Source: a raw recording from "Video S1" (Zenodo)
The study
The authors film interphase centrosome movement and γ-tubulin (TUBG1) in living human U2OS osteosarcoma cells, and compare cells with a compensating TUBG1-GFP against cells whose TUBG1 is partly depleted with Cas9 and a TUBG1 guide RNA.

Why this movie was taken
It shows the comparison line. These cells stably express an shRNA that lowers endogenous γ-tubulin by about 40-50%, an shRNA-resistant TUBG1-GFP that compensates, and RFP-centrin 2. Green is TUBG1-GFP (centrosomes and the γ-tubulin meshwork); magenta is RFP-centrin 2 (centriole marker); overlap looks white. There is one panel and no recorded stimulus. Each frame is a maximum-intensity projection of 10 confocal planes 1 µm apart, so depth and vertical movement are lost. There are 50 frames, one every 150 s, from 0 to 122.5 min by the authors' stated interval; no clock is printed. Pixel size is unknown and there is no scale bar. The source is a JPEG-compressed presentation video, apparently an enlarged crop, here shrunk, smoothed and given fixed contrast per colour. Fine flickering speckle, mainly magenta, is probably detector noise.

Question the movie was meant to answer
Where are the centrosomes and centrioles in these cells, and how, if at all, do their positions change over about two hours?

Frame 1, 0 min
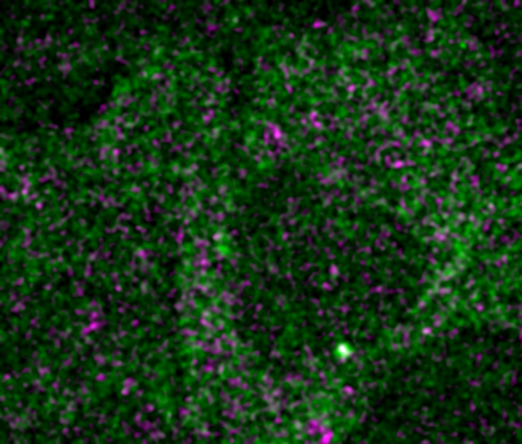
These U2OS cells organise their microtubules around a centrosome: a pair of centrioles, marked by RFP-centrin 2, surrounded by pericentriolar material where γ-tubulin ring complexes nucleate microtubules. TUBG1-GFP reports that γ-tubulin pool and also the larger cytoplasmic pool, which includes the meshwork the authors describe. In interphase, microtubules, dynein pulling and links to the nuclear envelope usually hold the centrosome near the nucleus, while still letting it shift. Here TUBG1-GFP compensates for the shRNA-lowered endogenous protein, so the movie should give the baseline of centrosome movement against which TUBG1-depleted cells are judged.

At the start, one cell has a single convincing centrosome, a compact focus where TUBG1-GFP and centrin 2 coincide. It sits at the edge of a broad area poor in TUBG1-GFP, probably the nucleus, with brighter cytoplasm on either side, so its position looks juxtanuclear, although the projection cannot show whether it lies beside, above or below. The two centrioles are not resolved, so its duplication state is unknown. A weaker TUBG1-GFP patch across the presumed nucleus lacks a clear centrin partner and could be meshwork or a dim centrosome. Most isolated centrin-channel specks are indistinguishable from noise, but a larger patch in the cytoplasm beyond the centrosome stands out without a TUBG1-GFP focus, perhaps RFP-centrin aggregates or vesicles. Nothing suggests a mitotic spindle; the cell appears to be in interphase.

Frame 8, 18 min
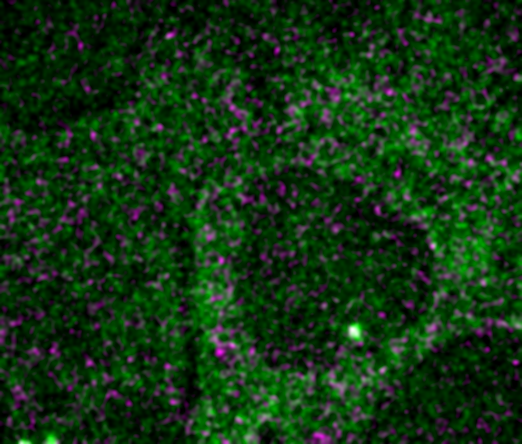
The centrosome is shifting slowly while keeping its association with the nucleus. Over 18 min the paired TUBG1-GFP and centrin 2 focus moves about a tenth of a nuclear width inward from the nuclear margin, in small steps and with no sudden jump. The nuclear outline and cell borders move less, so field drift alone does not explain it. The focus now lies within the nucleus's projected outline, so the centrosome is probably above or below the nucleus, perhaps shifted by unequal dynein pulling or by nuclear rotation. It looks elongated at about 5-12 min and more compact by 18 min, which could reflect centriole reorientation, but the pair is not clearly resolved.

The faint TUBG1-GFP patch noted across the nucleus did not persist, so it was probably not a second centrosome. From about 12 min, bright TUBG1-GFP foci enter the field beyond this cell's border. The two now visible, with some centrin overlap, are probably a neighbour's separated centrosomes or centrioles. They lie at the flank of a rounded TUBG1-GFP-poor area, probably that neighbour's nucleus, so they too appear juxtanuclear.

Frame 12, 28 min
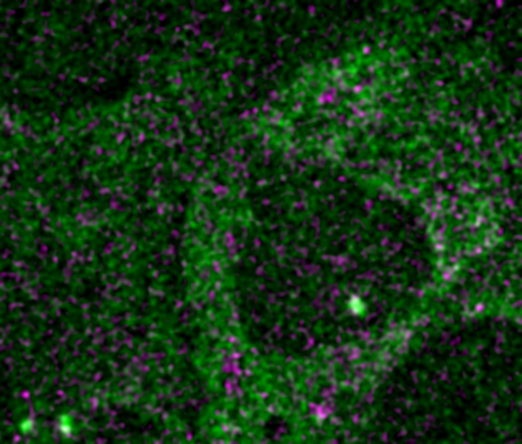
The centrosome keeps creeping inward over the presumed nucleus while holding its γ-tubulin, as expected if microtubule pulling is slightly unbalanced but its tethering persists. The paired TUBG1-GFP and centrin 2 focus moves a bit more than a tenth of a nuclear width, mostly early and late, with a near pause from 20 to 25 min. The nuclear margin shifts the same way about half as far, so part of this is probably movement of the whole cell or nucleus. The focus changes shape between frames, but its centrioles remain unresolved.

The neighbour's two foci are now clearly in view and persist with centrin overlap, which supports their being centriole-based. Once both are fully in the field, their separation grows by about a quarter, between 22 and 25 min, as the one nearer this cell moves away. Loosened linkage between centrosomes or centrioles could explain this, but so could tilting in the projection.

The centrin-channel patches in the cytoplasm beyond the main centrosome recur without a TUBG1-GFP focus, so RFP-centrin aggregates or vesicles remain the likely reading.

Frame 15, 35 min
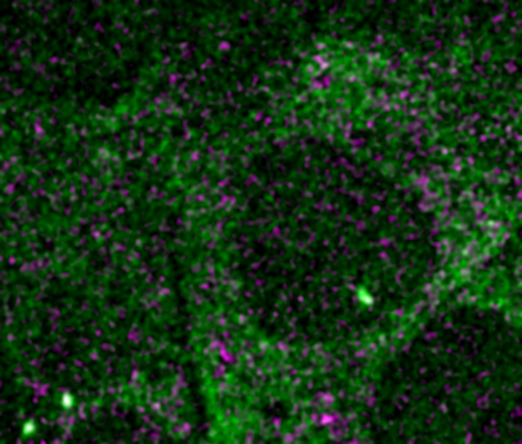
The neighbour's two foci now behave as partly independent bodies: the one nearer the main cell climbs along the flank of its own presumed nucleus while its partner stays almost in place, turning their axis by roughly 35°. Their separation barely changes until 32 min, then grows by about a quarter by 35 min, during the mobile focus's largest step. Tilting alone would not produce this turn within the plane. Both carry TUBG1-GFP and centrin 2, so a loosened linker with unequal microtubule pulling is plausible. In other cells a daughter centriole can roam while the mother stays put, but maternal identity is not marked here, and two duplicated centrosomes would fit too. A TUBG1-GFP-poor gap runs between the cells, supporting their assignment to a neighbour.

The main cell's centrosome moves only about a twentieth of a nuclear width, and the nuclear margin shifts similarly, so it may largely be carried with the nucleus. It remains one compact, paired focus, rounder at 32 min and elongated at 35 min, with its centrioles unresolved.

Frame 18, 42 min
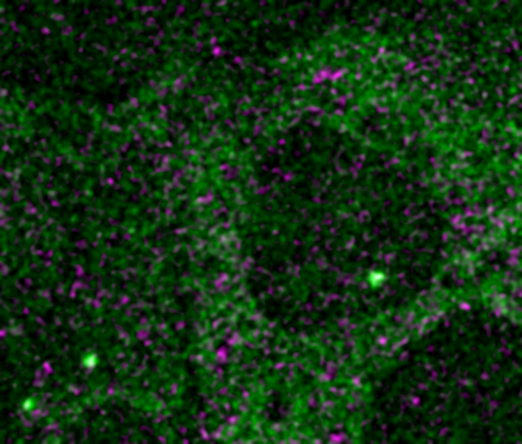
The neighbour's two foci are separating steadily, which suggests their linker no longer holds them close. Their spacing grows by about 60% over 7 min, with the largest step last, reaching roughly two-fifths of the main cell's nuclear width. In U2OS nuclei of typical size, that would exceed a tightly linked pair; other work finds a connecting linker in U2OS cells when centrosomes lie less than 2 µm apart (PMC4441491). The partner now moves too, but the focus nearer the main cell travels about twice as far in broadly the same direction. Their presumed nucleus hardly moves meanwhile, so the nearer focus is leaving it, by about a fifth of a nuclear width at 42 min, rather than riding on the cell. Unequal microtubule pulling or pushing would fit. Both foci keep TUBG1-GFP and centrin 2, so they probably retain nucleating capacity. Centriole roaming and separation of duplicated centrosomes both remain possible; no spindle is visible.

The main cell's centrosome moves about a tenth of a nuclear width, mostly by 38 min, then nearly stops. Its nucleus shifts similarly, supporting tethered transport. The focus stays elongated through 40 min while its long axis turns, then rounds by 42 min, as a close centriole pair reorienting might do.

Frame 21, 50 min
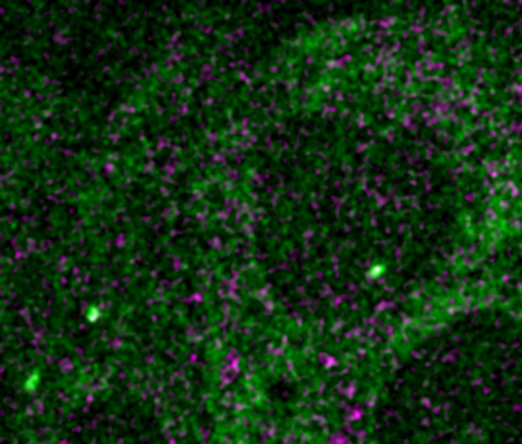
The neighbour's two foci keep moving apart, but the separation is now slowing, as if the forces on them are coming into balance. Their spacing grows by about a fifth, mostly between 45 and 48 min, then levels off at nearly half the main cell's nuclear width. Both move in much the same direction, but the one nearer the main cell again travels about twice as far and slows after 48 min, while its partner keeps creeping. Their presumed nucleus advances only slightly, so the nearer focus now stands about two-fifths of a nuclear width off it: its nuclear tether seems loose, and stronger microtubule forces on one focus are likely. The partner elongates at 48 and 50 min, which could mean that it contains two centrioles and would favour duplicated centrosomes over single roaming centrioles. Centrin 2 does not resolve two centrioles, so this stays a guess.

The main cell's centrosome moves only about a twentieth of a nuclear width while its nucleus and nearby cytoplasm advance about a tenth. It therefore lags and ends slightly closer to the nuclear margin, so its tether permits slippage. At 45 min centrin 2 is concentrated at one end of its elongated TUBG1-GFP focus, perhaps reflecting centriole orientation.

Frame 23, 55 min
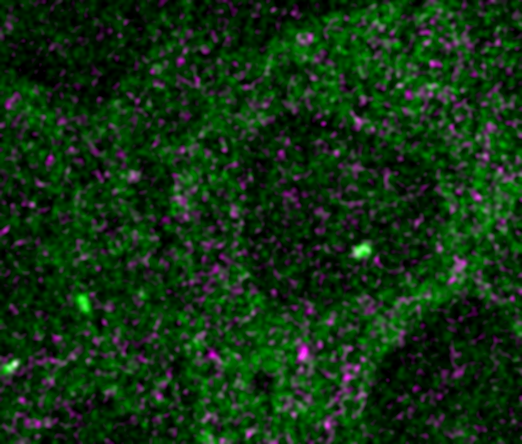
The neighbour's two foci remain uncoupled but are close to a balance: their spacing grows by only about 7%, mostly after 52 min. The earlier pattern reverses, with the partner now moving farther than the focus nearer the main cell. The partner roughly follows the surrounding cytoplasm while the nearer focus lags, so the forces on the two still differ.

The main cell's centrosome moves about a tenth of a nuclear width, but relative to a TUBG1-GFP-poor spot in its cytoplasm only about half that. Structures in both cells shift similarly, so field drift or collective movement probably accounts for much of the travel, and some earlier "transport with the nucleus" may be the same. The focus lengthens at 52 min and broadens by 55 min, consistent with a reorienting centriole pair.

Centrin 2 overlap fades at the nearer focus and strengthens at its partner, probably from weak signal or focal changes rather than centriole loss. Because the nearer focus now elongates too, elongation no longer singles out the partner; two duplicated centrosomes become somewhat more plausible, though not resolved.

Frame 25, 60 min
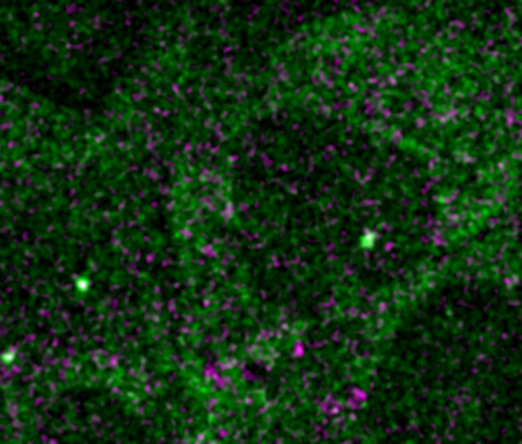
The neighbour's two centriole-containing foci remain uncoupled, and the one nearer the main cell is again the more mobile. It travels about twice as far as its partner, reversing the previous interval, and their spacing grows by about 8%, mostly by 58 min. The forces on them therefore seem to fluctuate rather than settle into the balance I suggested. Centrin 2 returns to the nearer focus at one end by 58 min and near its centre by 60 min, confirming that its centrioles were not lost. Both foci become more compact, perhaps because a centriole or closely spaced pair tilts toward the viewing axis. Their elongation thus remains weak evidence for duplicated centrosomes.

The main cell's centrosome stays over the presumed nucleus, moving only about a twentieth of its width. Its step after 58 min closely matches the TUBG1-GFP-poor spot in the cytoplasm, so it was probably carried by cell movement or field drift. Centrin 2 lies toward one end at 60 min, but the centrioles remain unresolved.

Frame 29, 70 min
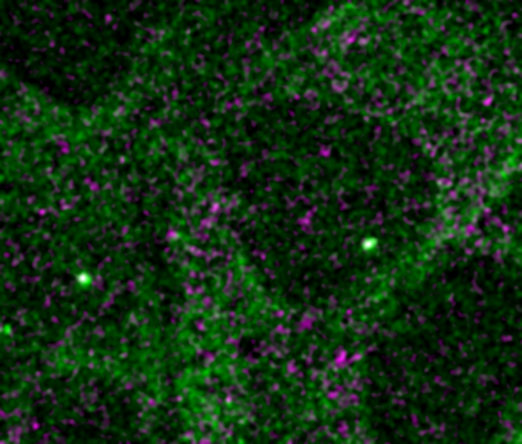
The neighbour's two centriole-containing foci now draw closer, so separation of the pair is reversible rather than a one-way process. Their spacing peaks at 62 min, when the focus nearer the main cell takes its largest step and stands more than half a nuclear width from its own presumed nucleus, then falls to about 10% below its 60 min value. That focus reverses after 62 min, turning back toward its nucleus, while its partner keeps going at nearly the pace of the TUBG1-GFP-poor spot, turning their axis by roughly 10°. Fluctuating microtubule forces on one focus, with its partner carried by cytoplasm, could explain this; it need not mean the linker has re-formed. In other work, U2OS is among the lines whose centriole pairs split transiently and rejoin (PMC5918241). The partner nears the field edge, so its late position and lost centrin overlap are uncertain.

The main cell's centrosome also reverses after 62 min, while the cytoplasm beyond the nucleus advances. It ends nearer that nuclear margin, so it is not simply carried with its surroundings, as I suggested for the last step. Its TUBG1-GFP focus is elongated until 68 min and more compact by 70 min, consistent with centriole reorientation.

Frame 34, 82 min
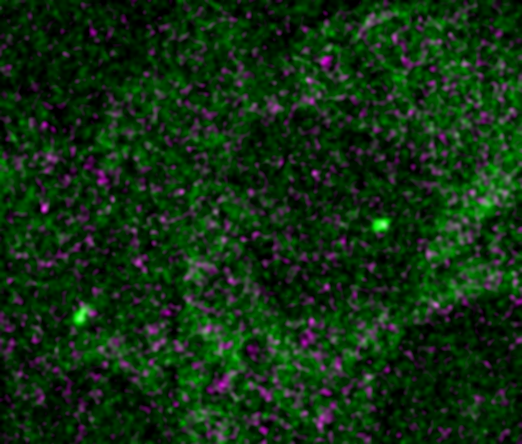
The main cell's centrosome makes its clearest repositioning so far, moving inward over the presumed nucleus and undoing most of the approach to the nuclear margin noted at 70 min. It barely moves until 75 min, then steps about an eighth of a nuclear width by 78 min before slipping back by about a third of that. The TUBG1-GFP-poor spot shifts the same way only about a third as far and the nuclear margin little, so drift explains only part. A brief imbalance in microtubule pulling within a persistent nuclear tether is plausible.

The neighbour's nearer focus travels the opposite way, about a fifth of a nuclear width, mostly before 78 min, then nearly stops. This is a return toward its own presumed nucleus: the gap between them roughly halves, suggesting that pulling toward the nucleus has been regained. These opposing paths rule out common field drift as the main cause. Its partner leaves the field after 72 min, so their spacing can no longer be followed.

The main focus stays elongated, with centrin 2 toward one end at 75-78 min. Its weak overlap at 82 min, after strong overlap at 80 min, probably reflects signal or focus rather than centriole loss.

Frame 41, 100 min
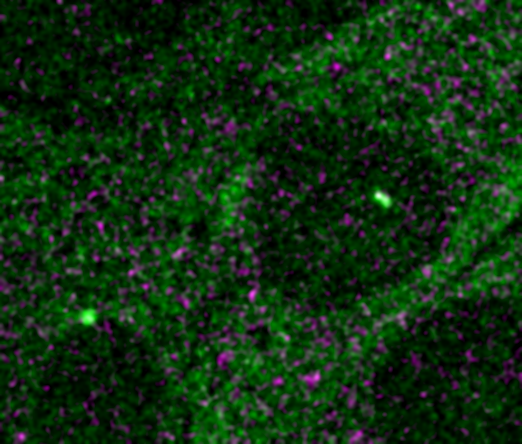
The neighbour's remaining focus completes its return to its nucleus and then moves with it, so its earlier near stop was only a pause. It travels about a fifth of the main cell's nuclear width by 88 min, coming to lie against the rounded TUBG1-GFP-poor area that is probably its own nucleus. The main centrosome dips briefly at 85 min but ends with little net shift, like the cytoplasmic spot, so microtubule forces local to the neighbour are likely. By 100 min the focus has retraced that distance, but now the nuclear edge advances equally and stays in contact with it, while the main cell's nucleus hardly advances. A re-established nuclear tether fits this better than field drift. Its partner stays out of view.

The main cell's centrosome shifts about an eighth of a nuclear width, mostly after 90 min, past the middle of its nucleus, which barely moves in that direction. It therefore travels across the nuclear surface in projection, again showing a tether that permits sliding. Its elongated focus turns by roughly 60° between 90 and 100 min, and centrin 2 now overlaps much of its length. This is the best sign yet of a close centriole pair reorienting, though still not clearly resolved. Centrin 2's return by 85 min confirms that centrioles were not lost.

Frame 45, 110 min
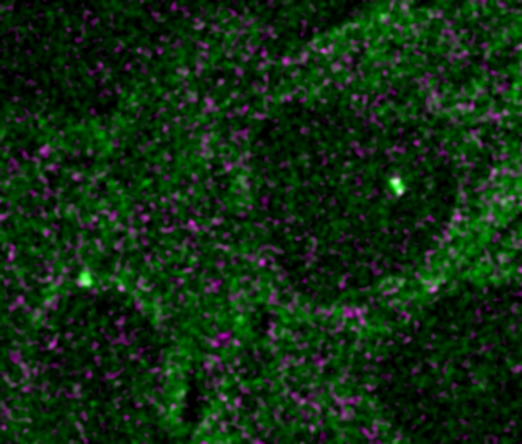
The neighbour's focus continues to travel with its presumed nucleus. It moves about a fifth of the main cell's nuclear width, nearly all after 105 min and fastest after 108 min, while the rounded TUBG1-GFP-poor area it borders advances by about three-quarters as much. This strengthens my reading of that area as its nucleus and suggests a nuclear tether. The shift far exceeds that of the main cell's cytoplasmic spot, so the neighbour probably moved or changed shape. A narrow TUBG1-GFP-poor slit lengthens beside it, perhaps a gap opening between cells. The focus has two lobes at 108 min, modestly favouring a centriole pair and hence duplicated centrosomes.

The main cell's centrosome shows its centrioles best here: centrin 2 separates into two spots within the one TUBG1-GFP focus at 105 min and again at 110 min, about a twentieth of a nuclear width apart, probably the two adjacent centrioles. Its axis ends turned roughly 20°. The focus moves about a tenth of a nuclear width, mostly by 105 min, when the cytoplasmic spot and nucleus have scarcely moved; the spot shifts mainly afterwards. Local forces therefore probably contribute alongside shared movement.

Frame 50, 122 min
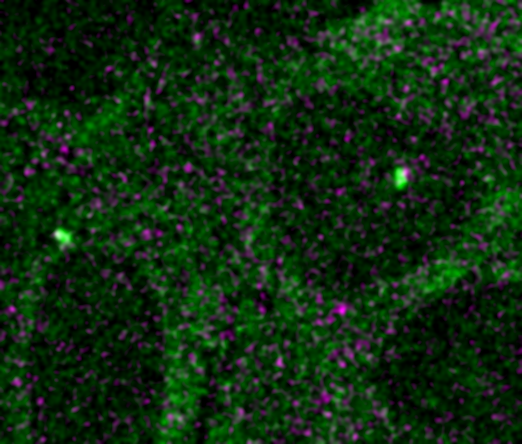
The neighbour's focus keeps moving with its presumed nucleus, supporting a nuclear tether. It travels roughly a fifth of the main cell's nuclear width along its earlier course, in two bursts, by 112 min and from 115 to 120 min, then turns sideways by 122 min. The nuclear edge advances too. Its axis swings by roughly 70° over the last step, with centrin 2 at one end, but centriole number remains unresolved. The slit beside this cell narrows after 115-118 min, so it was not a steadily opening gap.

The main cell's centrosome steps a tenth of a nuclear width by 112 min, hovers, then largely returns after 120 min. Neither the cytoplasmic spot nor the nucleus makes that return, so local microtubule forces probably contribute. Centrin 2 fades and reappears without loss of the focus.

Over two hours, this centrosome moves with reversals from the edge of its nucleus to roughly a fifth of a nuclear width from the centre, reached by about 90 min, and then hovers there. The neighbour's nearer focus roams more, leaving its nucleus and returning to it. No spindle appears, consistent with interphase tethering that permits movement.

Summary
Centrosomes pair centrioles (RFP-centrin 2) with γ-tubulin (TUBG1-GFP) that nucleates microtubules; in other work, microtubule forces and nuclear links set their position. Here the main cell's centrosome starts at the edge of its presumed nucleus (0 min), lies inside that outline at 35 min and about a fifth of a nuclear width from its centre by 122 min. Its net path is most of a nuclear width, but about half that relative to the nucleus, which itself moves. The inward course is largely complete by about 90 min, with reversals at 62-70 min and after 120 min. A neighbour's two foci enter from about 12 min beside its presumed nucleus and separate to a peak at 62 min, when one stands over half a nuclear width from that nucleus. They then draw slightly closer before the partner leaves view after 72 min. The remaining focus returns to its nucleus by 88 min and then travels with it. TUBG1-GFP foci persist while visible; centrin overlap fluctuates. No spindle appears.

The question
Partly answered. The main centrosome is clearly located, beside or over the presumed nucleus, in every frame. It moves inward in small steps, with some reversals: at 0-28, 52-55, 75-78 and 90-100 min it outpaces its nucleus, whereas at 28-42 min it is largely carried with it. The neighbour's foci change spacing, wider at 55 than 35 min, which drift cannot explain; only one remains at 82 and 122 min. Neighbouring nuclei move by different amounts, so uniform drift cannot explain all the motion either. Centrioles are mostly unresolved, although two centrin spots in the main focus at 105 and 110 min probably mark a pair. Without a nuclear marker, depth or scale, true 3D movement and speed remain unanswered. The companion TUBG1-depleted movie also lacks a scale and shows no nuclear or TUBG1 signal, so it cannot settle γ-tubulin dependence here.

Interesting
First, the neighbour's foci separate and partly re-approach, and one leaves its nucleus and returns, without a visible spindle. This could be a loosened linker between duplicated centrosomes, or a roaming centriole; U2OS centriole pairs can split transiently and rejoin in other work (PMC5918241). I am confident of the spacing changes, not their cause. Maternal-centriole (CEP164), linker (rootletin) and cell-cycle (PCNA) markers would distinguish them.

Second, the main centrosome shifts from the nuclear edge toward its middle. Microtubule pulling, nuclear rotation or a nuclear shape change could do this. I am confident of the projected shift and unsure of the mechanism. A nuclear label, 3D tracking, and acute dynein inhibition or nocodazole would test it.

Third, centrin-channel patches recur in the cytoplasm beside the main nucleus without a TUBG1-GFP focus, from 0 to 122 min. They could be overexpressed centrin aggregates, satellites or RFP in lysosomes. They exceed the noise throughout, but lie in several places, so they are probably not one structure. Centrin and PCM1 staining, a lysosomal dye and RFP-only cells would tell.

